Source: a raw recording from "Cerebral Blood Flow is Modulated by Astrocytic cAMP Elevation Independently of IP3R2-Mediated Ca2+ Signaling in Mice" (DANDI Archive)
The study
Astrocytes wrap the brain's blood vessels. The authors ask whether a rise in astrocyte cAMP changes vessel diameter, and whether that needs calcium release through the IP3 receptor type 2. In test mice, astrocytes carry bPAC, a bacterial enzyme that makes cAMP under blue light. Astrocyte cAMP, astrocyte calcium or labelled plasma is imaged.

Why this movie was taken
It is one of many recordings, from the control group compared with bPAC mice. The mouse is a C57BL/6j female, 10 weeks old, awake. The somatosensory cortex is seen from above with a one-photon macroscope. A red calcium indicator in astrocytes brightens as calcium rises; vessels are dark and single cells are not resolved. Left: fluorescence, fixed contrast. Right: smoothed brightness change from the first 14 s (mid-grey none, white brighter, black dimmer; -20% to +20%). Blue light is on from 14.2 to 15.2 s; the even flash then is light leaking into the camera. The clip is an excerpt, 0 to 89.4 s, 150 frames, each averaging 3 raw frames taken at 5 per second. Motion and bleaching are not corrected; blood volume, movement and bleaching also change brightness. Scale not recorded; the view may be rotated or mirrored.

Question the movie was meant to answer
Does the astrocyte calcium signal change after a blue-light pulse in a control mouse, and if so when and where?

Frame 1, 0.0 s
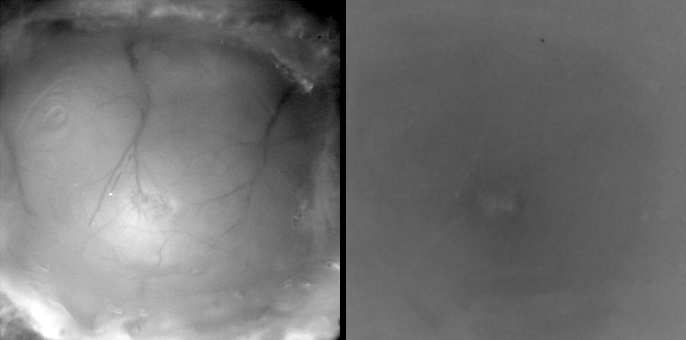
Astrocytes tile this cortex, and their endfeet ensheath the vessels that cross it, so they sit between neurons and blood supply. Pooled fluorescence from many astrocytes makes the bright field, and haemoglobin absorbs light along the branching surface vessels, which stand out dark. In other work, astrocyte calcium rises largely when Gq-coupled receptors, such as alpha-1 adrenoceptors driven by noradrenaline during arousal, generate IP3 and open IP3R2 channels on the endoplasmic reticulum (PMC10290529, PMC12293227). bPAC would add cAMP under blue light. This control lacks that drive, so the pulse at 14.2 s tests what light alone does, including any startle or arousal in an awake mouse.

No blue light has yet arrived, so this is spontaneous activity. Most of the cortex lies 5-7% below its pre-stimulus average, which implies that the signal is higher at some point in the remaining pre-stimulus seconds. The average is therefore not a resting level: the astrocytes may be quiet now and more active later, although blood volume could contribute. A mottled dark patch at the end of the central vessel and a short dark line beside one branch are less dimmed than the tissue. The line does not join the vascular tree and is absent from a later recording of this mouse in which the vessels keep their pattern, so it is probably a fibre on the window; the patch has also largely changed by then, and is more likely surface residue or old blood than a bed of fine vessels. Both probably mix in light that does not come from astrocytes.

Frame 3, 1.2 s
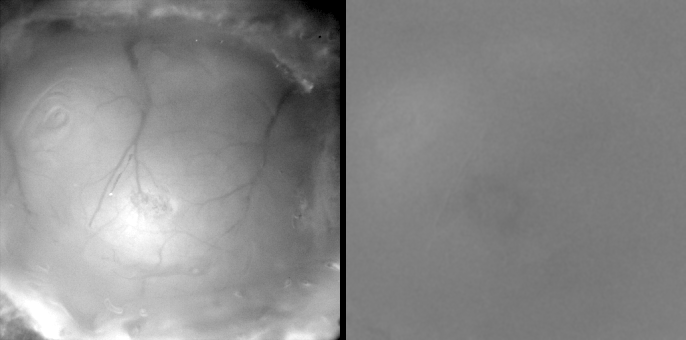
The cortex-wide signal climbs back to its pre-stimulus average within about a second, before any blue light, so this rise is spontaneous. Most of the tissue goes from 5-7% below baseline to near zero in two steps, and the cortex beside the ring-like feature leads, ending 1-2% above. That unevenness suggests more than a uniform change in illumination. The vessels also shift very slightly sideways over the same second, so the animal is probably moving. In other awake mice, astrocyte calcium follows movement, typically a couple of seconds later (PMC10278990), so a shared noradrenergic drive on the astrocytes could produce a broad rise, provided the arousal began before the clip. A shift in blood volume or the movement itself could also contribute.

Tissue at and around the mottled patch rises too, from about 7% to 1% below baseline, but trails the rest, so that territory is delayed rather than inert. No vessel visibly changes calibre.

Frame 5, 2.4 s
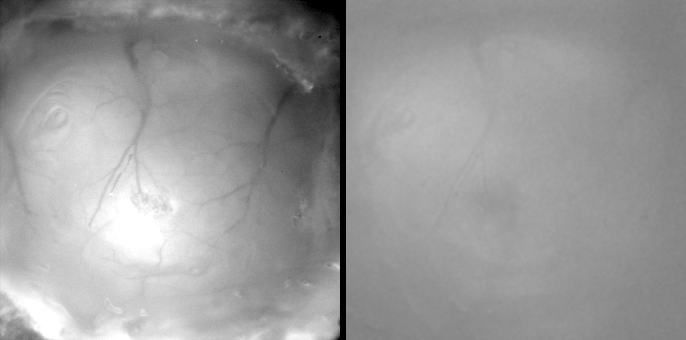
The astrocytes are probably entering a spontaneous, cortex-wide calcium rise, since the signal keeps climbing past its pre-stimulus average to roughly 3-9% above it with no blue light yet. The cortex beside the ring-like feature leads at about 8-9%, and tissue around the mottled patch and near the outer vessels trails it by roughly half a second. Such near-synchrony fits many astrocytes sharing an input such as noradrenaline released during arousal, with IP3R2 release a likely route, better than a slow wave passing from cell to cell.

The shadows of the central vessels have deepened by about a third since the first frame, while the outlines of the bone keep the same strength. A brighter lamp would have strengthened both, and blood draining from the surface vessels would have weakened the shadows. Brighter emission from the tissue behind the vessels is the simplest reading, although blood in unresolved capillaries, and the slight movement, remain possible contributors. No calibre change is resolved.

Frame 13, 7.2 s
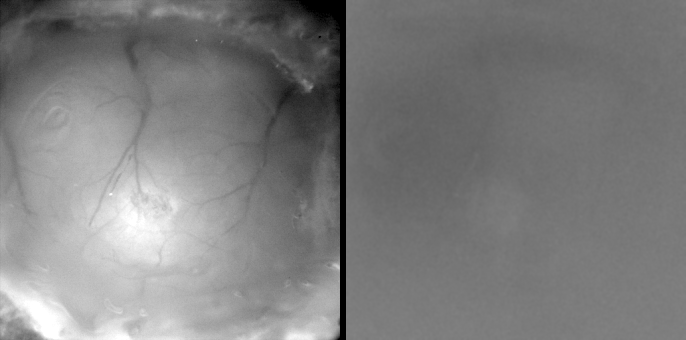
The cortex-wide rise peaks and reverses before any blue light, as a complete event of the kind astrocyte populations produce on arousal. Most of the tissue reaches about 9-12% above baseline at 4.2 s, then falls to baseline soon after 6.6 s and a few percent below by 7.2 s; the rise lasts about 5 s at half height. The vessels shift slightly sideways between 1.2 and 3.6 s and the peak follows, the order reported in other awake mice, where astrocyte calcium lags movement by a few seconds (PMC10278990). Noradrenaline-driven, IP3R2-dependent release is therefore a good candidate, although slow vasomotion changing haemoglobin absorption is not excluded.

The cortex beside the ring-like feature rose first and is now lowest, while tissue around the mottled patch peaks slightly later and falls last. This is not a return to the pattern at 0.0 s, when that surrounding tissue was the most dimmed and only the patch itself stayed brighter. No calibre change is resolved. Any response to the pulse must stand out from such spontaneous events.

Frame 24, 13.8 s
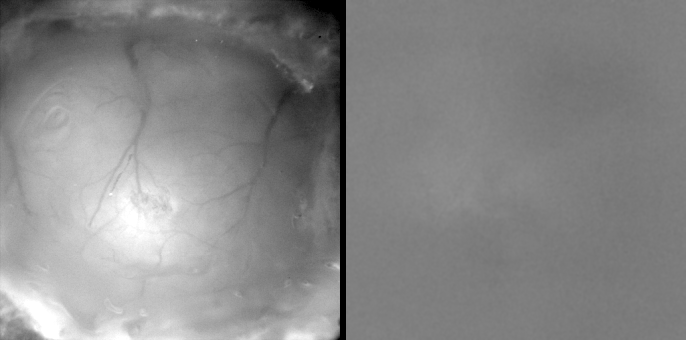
The cortex completes its return and starts a smaller rise before the blue light, with its signal reaching roughly 5-9% below average at 8.4-9.6 s, then recovering mostly between 10.8 and 12.6 s. The trough is deepest within the exposed cortex and weak at the margins, so the change arises mainly in the tissue rather than in the excitation lamp. The brain shifts sideways at 11.4-12.0 s, and the bone edge appears to move too; the trunk and branches of the central vessel stand out against the cortex in just those frames. Movement of the animal therefore probably produces these lines, although a brief loss of blood from surface vessels could add to them.

The tissue goes on recovering after the shift is over, with a small crest near 13.2 s. A modest arousal-linked astrocyte calcium rise would follow movement in this way, and blood volume could contribute. By 13.8 s most tissue is at its average, with cortex between the upper central vessel and its neighbour slightly low. The pulse therefore arrives while the cortex is still raised above its recent trough, and a later drift alone would not show a response.

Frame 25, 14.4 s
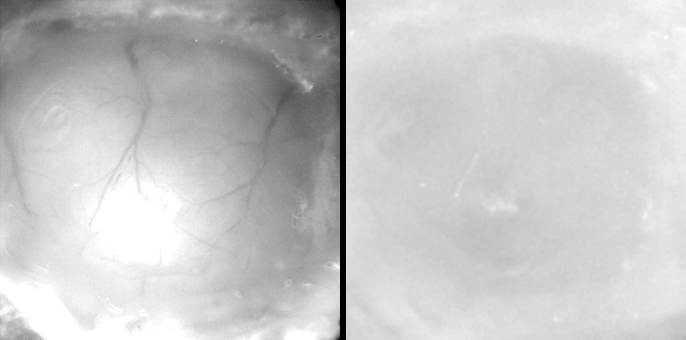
The blue pulse is now reaching the cortex, but the astrocytes' calcium cannot be read while it is on. Signal jumps from near baseline to roughly 11-15% above it across the whole field between consecutive frames, and the bone and window margins, which should hold little responsive astrocyte tissue, rise at least as much as the cortex. Gq-driven IP3R2 release typically takes a second or more to develop and would favour the exposed cortex, so this is blue light leaking into the camera. The extra-bright spots at the mottled patch, along the fibre-like line beside one branch and at the bone edge fit local reflection, and the brightest cortex gains proportionally less, as expected when stray light adds to an already strong signal.

Without bPAC, these astrocytes should make no light-driven cAMP. A startle or arousal response could be starting underneath, but only frames after 15.2 s can show it, against the spontaneous swings of up to about 10%.

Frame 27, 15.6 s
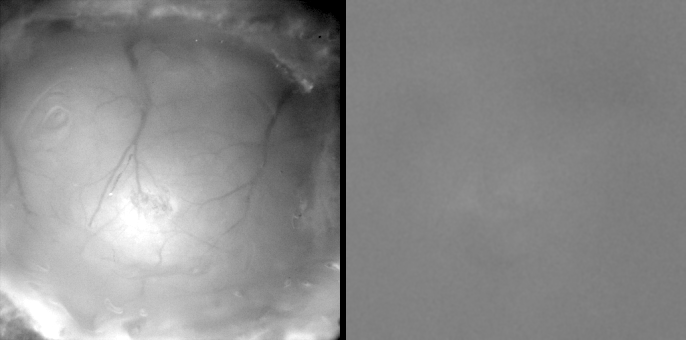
The astrocytes show no calcium rise that outlasts the blue light so far. The cortex-wide signal falls from roughly 13% above baseline to about 9% at 15.0 s, then to within a percent or two of baseline by 15.6 s, the first frame after the pulse. Astrocyte calcium usually takes seconds to clear through pumps such as SERCA. A drop this abrupt, shared by tissue and bone margins, confirms that the flash was leaked light, and the intermediate level at 15.0 s fits a frame only partly lit. The extra-bright spots at the mottled patch and the fibre-like line vanish too, supporting reflection.

What remains resembles the pre-pulse state: cortex between the upper central vessel and its neighbour is slightly low, and tissue around the patch slightly high. No vessel visibly changes calibre. This excludes a large immediate response but not a slower one, since arousal-driven IP3R2 release could still develop over the next few seconds.

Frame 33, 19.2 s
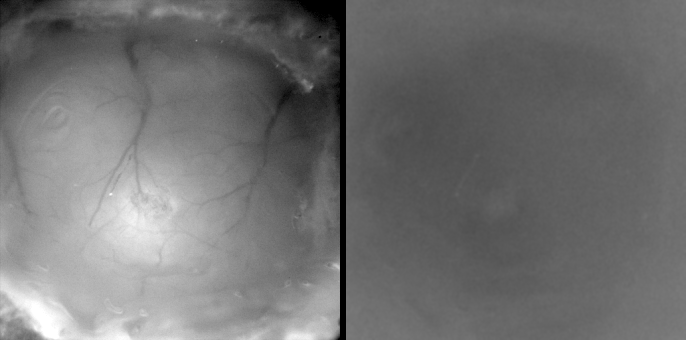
The cortex gives up its pre-pulse level after the pulse, with no sign of an evoked astrocyte calcium rise. The signal stays near baseline or about 1% above it until 16.8 s, then falls steadily to roughly 5-7% below by 19.2 s. Cortex beside the ring-like feature leads and dims most, margins dim less, and tissue around the mottled patch lags at first, much as near 7 s.

The rate and depth fit the fall that ended the earlier spontaneous event, and the brain now lies still, so the likeliest reading is that calcium raised during the movement before the pulse is running down. Vessel shadows are about 5% deeper than the tissue brightness predicts, so a little extra blood volume may add to the dimming. The short line that stands out by 18.6-19.2 s is the one that lit up with the flash, so it reflects light rather than showing a vessel filling. No calibre change is resolved. A startle-evoked blood flow increase, beginning 2-3 s after light onset, cannot be excluded from one trial.

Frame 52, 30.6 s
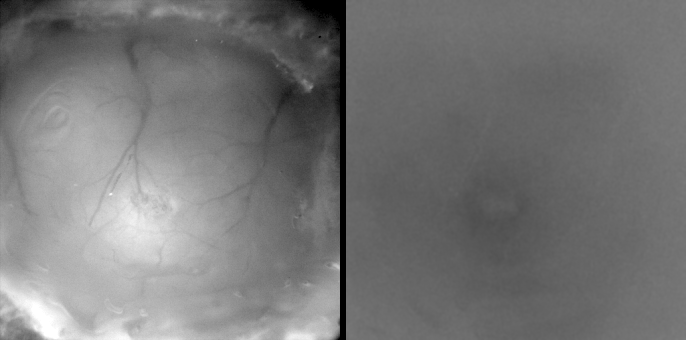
The cortex settles toward a lower level after the pulse, interrupted by one small rise and the start of another, and shows no evoked astrocyte calcium rise. Its signal falls to about 8-10% below average by 21.6 s, recovers to 5-6% below near 24.0 s, sinks to roughly 9-11% below at 27.6 s, then climbs to about 4-5% below by 30.6 s. The cortex beside the ring-like feature recovers well, while a ring around the mottled patch remains darkest.

The average used as baseline includes the strong event near 4 s, so this level is better read as the quiet state of the tissue than as a lasting inhibition. The two rises begin at 22.2 and 28.2 s with a quicker brightening of the margins and fainter vessel shadows, and the tissue follows. Slight movement or a brief loss of surface blood would explain the margins and vessel lines; a weak, arousal-linked astrocyte calcium rise could explain the slower tissue part, but this is uncertain at such small size. No calibre change is resolved. The patch stays less dimmed throughout, so its contrast is not merely a lag; light that does not come from astrocytes probably contributes.

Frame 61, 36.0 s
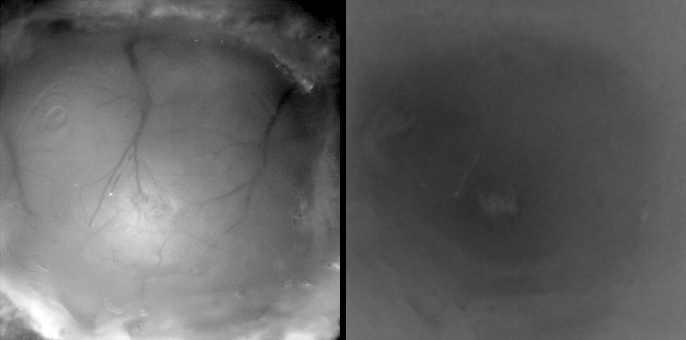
The cortex completes another brief brightening, probably a small spontaneous astrocyte calcium event, then returns to its low resting level. The signal reaches about baseline at 32.4 s, roughly 10% above the surrounding troughs, falls slightly by 33.6 s, then drops faster to about 8-12% below average by 36.0 s. The rise lasts about 5 s at half height. The cortex beside the ring-like feature dims most and the margins least.

The brain shifts sideways at 31.2 s, and the central trunk and both branches stand out in that frame; the tissue crests about a second later, when the shift has almost reversed. Movement therefore probably explains the lines, and arousal accompanying it the tissue rise, although blood leaving the vessels could contribute to both. As the signal falls only the short line ending at a fixed bright speck and the mottled patch stay brighter. Both lit up with the blue flash, so reflection probably dilutes their dimming. No calibre change is resolved. Coming about 17 s after the pulse, this event is hard to attribute to the light.

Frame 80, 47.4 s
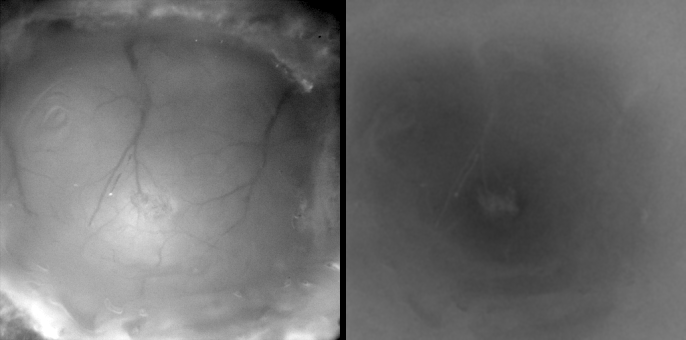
The cortex rests at a low, nearly flat level for about 10 s and only then starts to brighten. Its signal remains roughly 8-13% below average from 36.0 to 45.6 s, deepest around the mottled patch near 44 s at about 14%. The brain hardly moves during this time, so the plateau is most simply the quiet state in which astrocytes lack an arousal drive, rather than an active dimming; extra blood volume cannot be separated from it. Some bleaching may have lowered the level slightly.

By 47.4 s the brain has shifted a little and the margins and outer cortex have brightened, ahead of tissue around the patch, which stays lowest. The central trunk and its branches stand out again, with a bright wedge by the upper end of the neighbouring large vessel. The vessel shadows are shallower than the tissue brightness predicts, which fits displacement, or a brief loss of blood as the animal moves. No calibre change is resolved. The long flat plateau does not fit a regular vasomotion rhythm.

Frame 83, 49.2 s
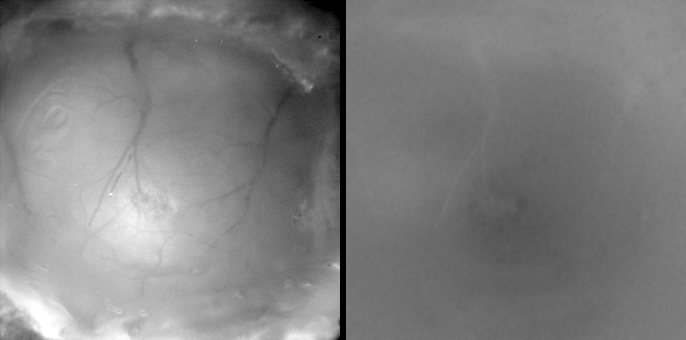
The cortex brightens quickly out of its quiet state: most of the tissue climbs from roughly 8-10% below average to 2-5% below within 1.8 s. The cortex on the side of the ring-like feature rises furthest, while tissue around the mottled patch lags at about 6% below. The brain has stayed slightly displaced since 47.4 s, so the animal is probably moving, and this is likely the start of an arousal-linked astrocyte calcium event. The signal has not yet passed its pre-stimulus average, but that average includes an earlier event, so a calcium rise does not have to exceed it. At 34 s after the pulse it is unlikely to be evoked.

The central trunk and both branches stay brighter than the tissue, and vessel shadows remain about 8% weaker than the tissue brightness predicts. Movement, or blood leaving the surface vessels, could produce this, so blood volume may add to the early rise. The short line ending at the bright speck fades and the patch loses contrast as the surroundings recover, as expected of reflected light. No calibre change is resolved.

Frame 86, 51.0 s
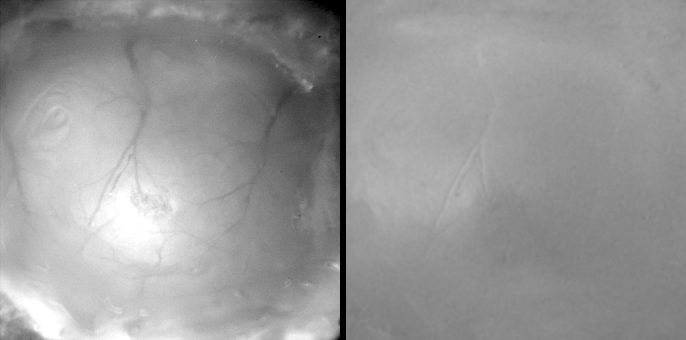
The cortex keeps brightening and passes its pre-pulse average clearly for the first time since the flash. Within 1.8 s most tissue goes from a few percent below baseline to roughly 1-7% above. Cortex between the central vessel and its outer neighbour, beside the ring-like feature, leads, while tissue around the mottled patch lags near baseline.

The animal is almost certainly moving. The brain's sideways shift is now the largest of the recording, paired light and dark edges sharpen along the central vessel's branches, the bright speck turns relatively dark, and faint outlines appear at the ring-like feature and bone edge, as expected when structures shift slightly.

Movement usually accompanies arousal, when noradrenaline can drive IP3R2-dependent astrocyte calcium release, so the broad rise is probably such an event still building. Displacement accounts for the edges but not easily for a territory-by-territory rise; falling blood volume or a focus shift could add to it. About 36 s after the pulse, it is most likely spontaneous.

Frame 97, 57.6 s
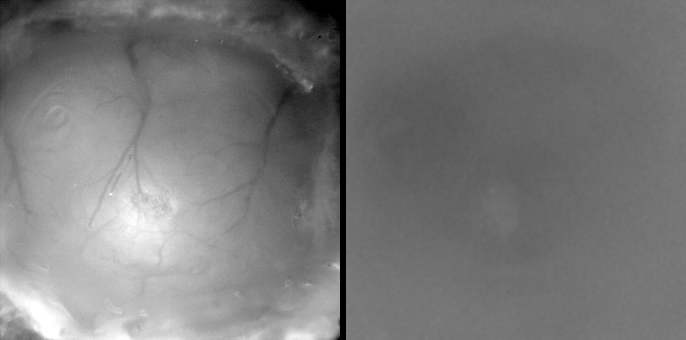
The astrocytes probably complete a movement-linked calcium event. The cortex peaks about 5% above average near 52.2 s, after the largest displacement has ended, dips to about 1% above by 53.4 s, rises again to about 3% near 55.2-55.8 s, then falls to about 3-5% below by 57.6 s. Counted from the quiet level before it, the event is roughly 15% high and lasts about 9 s at half height. A delay of a second or so behind movement fits the few-second lag of astrocyte calcium reported in other awake mice (PMC10278990).

The animal moves again: paired edges along the central vessel and its branches fade by 52.2-53.4 s, then reappear at 54.0 s, just before the second crest. In other awake-mouse work, locomotion also increases cortical blood volume (PMC9010417), so added haemoglobin could speed the later dimming, although calcium running down explains it without that. The cortex beside the ring-like feature dims first and most, while the mottled patch and the tissue around it lag. No calibre change is resolved, and this late event is unlikely to be a response to the pulse.

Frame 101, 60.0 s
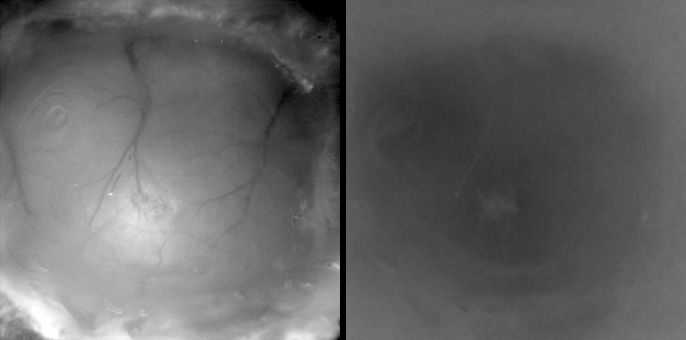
The cortex returns toward its quiet level, reaching about 7-11% below average, close to its earlier troughs near 36-45 s. The signal falls fastest up to 58.8 s and more slowly afterwards. Cortex between the ring-like feature and the central vessel stays lowest, while the margins lose only about 4-5%. The brain is nearly still again, so the end of an arousal-linked astrocyte calcium rise is the simplest explanation; an increase in blood volume after movement could add to the dimming, and no calibre change is resolved.

Tissue just beyond the mottled patch is late to dim: the relatively bright oval at 57.6 s shrinks by 60.0 s to the patch itself. The oval therefore combined a lagging area with a fixed core. The core, the line with its bright speck and the ring outline gain contrast as surrounding tissue darkens, consistent with reflected light diluting their dimming.

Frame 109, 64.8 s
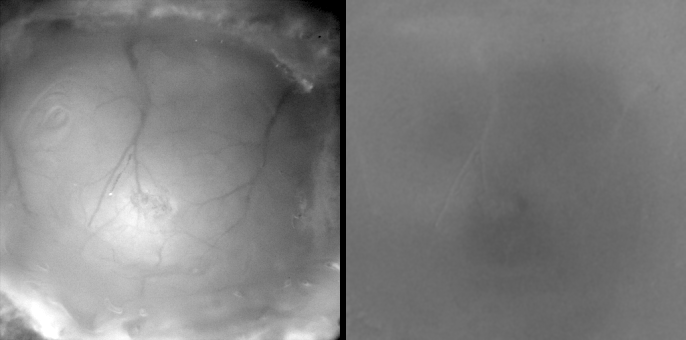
The cortex bottoms out near 60.6-61.2 s and then brightens, from about 8-12% below average to roughly 1-5% below by 64.8 s, probably as another spontaneous astrocyte calcium rise. The margins and the cortex toward the ring-like feature rise furthest, while tissue just beyond the mottled patch and across the central vessel lags. Almost 50 s after the light, this event is unlikely to be evoked.

The animal moves in short bouts: the brain shifts sideways at 61.2-61.8, 63.0 and 64.8 s and returns nearly to place at 64.2 s. The central trunk and its branches stand out by 61.8 s, fade at 64.2 s and reappear at 64.8 s, in step with these shifts, so displacement explains the lines better than slow vessel clearing does. The tissue brightens more steadily than the shifts come and go, as a slower calcium signal would, although falling blood volume could contribute; no calibre change is resolved. The bright speck and the patch lose contrast as the tissue recovers, again fitting reflected light.

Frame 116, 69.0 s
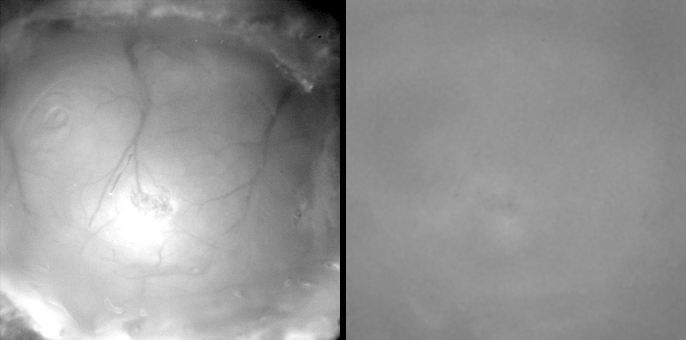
The cortex carries its rise past the pre-pulse average, from roughly 1-5% below at 64.8 s to about 2-4% above by 69.0 s, the first clear excess since the 52-56 s event. Tissue just beyond the mottled patch, lowest at the start, recovers last but furthest: a brighter centre appears within its dim surround by 67.2 s and reaches about 6% above baseline. The cortex toward the ring-like feature has levelled off near 2-3% while this territory overtakes it, the same order as in the event near 4-7 s.

The central vessel's lines are gone by 66.0 s, return when the brain shifts again at 67.8 s, and are gone by 69.0 s, while the cortex brightens overall. The lines therefore follow movement, and the slower tissue signal does not. An arousal-linked astrocyte calcium rise with regional delays fits this best; regional differences in blood volume could produce a similar order. The size and recurrence favour a spontaneous event, and the light ended almost 54 s earlier. No calibre change is resolved.

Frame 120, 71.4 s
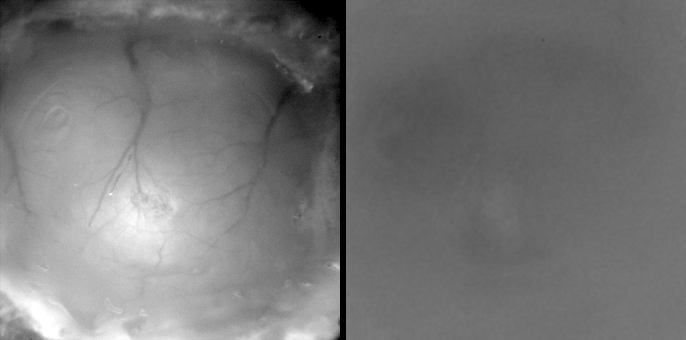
The cortex ends its brightening, completing an event that fits a population-wide astrocyte calcium rise in length: about 14% above the quiet level and about 7 s at half height. The signal holds at roughly 2-3% above average until 69.6 s, passes through it soon after 70.2 s, then falls steadily to about 3-6% below by 71.4 s. Cortex between the ring-like feature and the central vessel leads and reaches about 6-7% below, while the margins dim less.

Tissue around and just beyond the mottled patch, the last to peak, also falls last, from about 6% above to 3-4% below. The same regional order has recurred since before the pulse, so it belongs to the tissue rather than to the light. The brain has been still since the movement at 67.8 s, which fits calcium running down as arousal ends; blood volume rising after movement could add to the fall. The patch itself was darker than its bright surround and is now no longer so, as reflected light diluting swings both ways would predict. The faint line that reappears is the reflecting one beside the central branch, and no calibre change is resolved.

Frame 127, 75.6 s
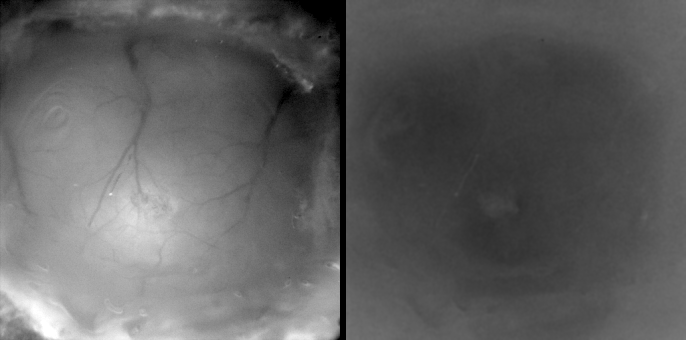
The cortex returns to its quiet level. Its signal falls from about 3-6% to 6-10% below the pre-pulse average by 72.6 s, then more slowly to roughly 8-12% below by 75.6 s, matching the troughs near 36-45 and 60 s. Cortex between the ring-like feature and the central vessel leads again. Tissue just beyond the mottled patch, last to fall, now joins it among the darkest areas, so this territory is delayed rather than weakly responsive.

The margins dim only about half as much, placing most of the change in the tissue. The brain lies still, so the end of an arousal-linked astrocyte calcium rise explains the fall most simply. More blood volume or slight bleaching could add to it, but no calibre change is resolved.

The patch, the ring outline and the line ending at the bright speck gain contrast, as expected if reflected light dilutes their dimming, so the line is not evidence of a vessel response. A minute after the pulse, this change is most likely spontaneous.

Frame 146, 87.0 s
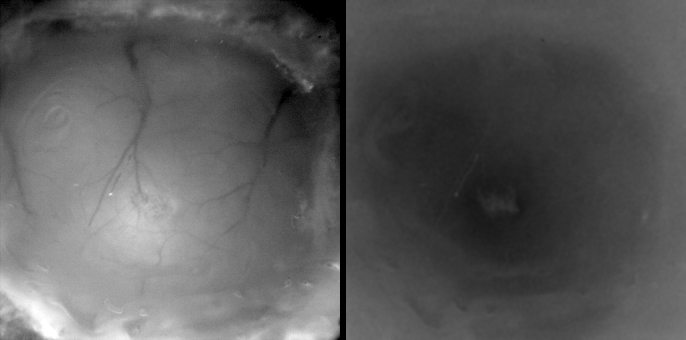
The cortex stays in a second prolonged quiet state and drifts to its lowest level yet. Most tissue sinks slowly from about 8-12% to 9-14% below the pre-pulse average. The cortex around the mottled patch falls to roughly 15% below by 87.0 s, overtaking the territory beside the ring-like feature, while the margins change little.

The brain hardly moves throughout, as in the plateau near 36-46 s, which also ended deepest around the patch. The absence of movement argues against sustained arousal and for astrocytes near their resting calcium; blood volume may still contribute. The tissue around the patch is the brightest in the field, so it has the most signal to lose when calcium is low. Bleaching should also be strongest there, but the same tissue stood about 6% above average at 69.0 s, and an anaesthetised recording of this mouse lost only about 2-3% in 90 s, so bleaching probably explains only a small part.

No calibre change is resolved. Over 70 s after the pulse, this drift is most likely spontaneous.

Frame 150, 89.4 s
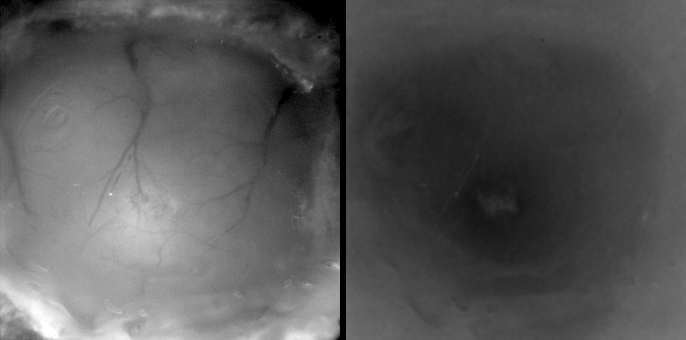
The cortex stays quiet to the end of the clip. Tissue around the mottled patch remains deepest, roughly 15-16% below the pre-pulse average, and the rest falls by less than one percent. The plateau has now lasted about 14 s without movement of the brain and without the rise that ended the earlier one. Resting astrocyte calcium is the simplest reading, though blood volume cannot be separated from it and no calibre change is resolved.

Across the recording, this control cortex shows no astrocyte calcium increase attributable to the light: the flash signal vanished with the pulse, and the next clear rise, near 32 s, came about 17 s later with a movement. The larger rises near 4, 52 and 69 s also accompanied or followed movement, and probably report arousal-linked astrocyte calcium. The fall after the pulse was a return to the quiet level, but one trial cannot exclude a small arousal or blood-flow response. Troughs have deepened since the start, partly through modest bleaching.

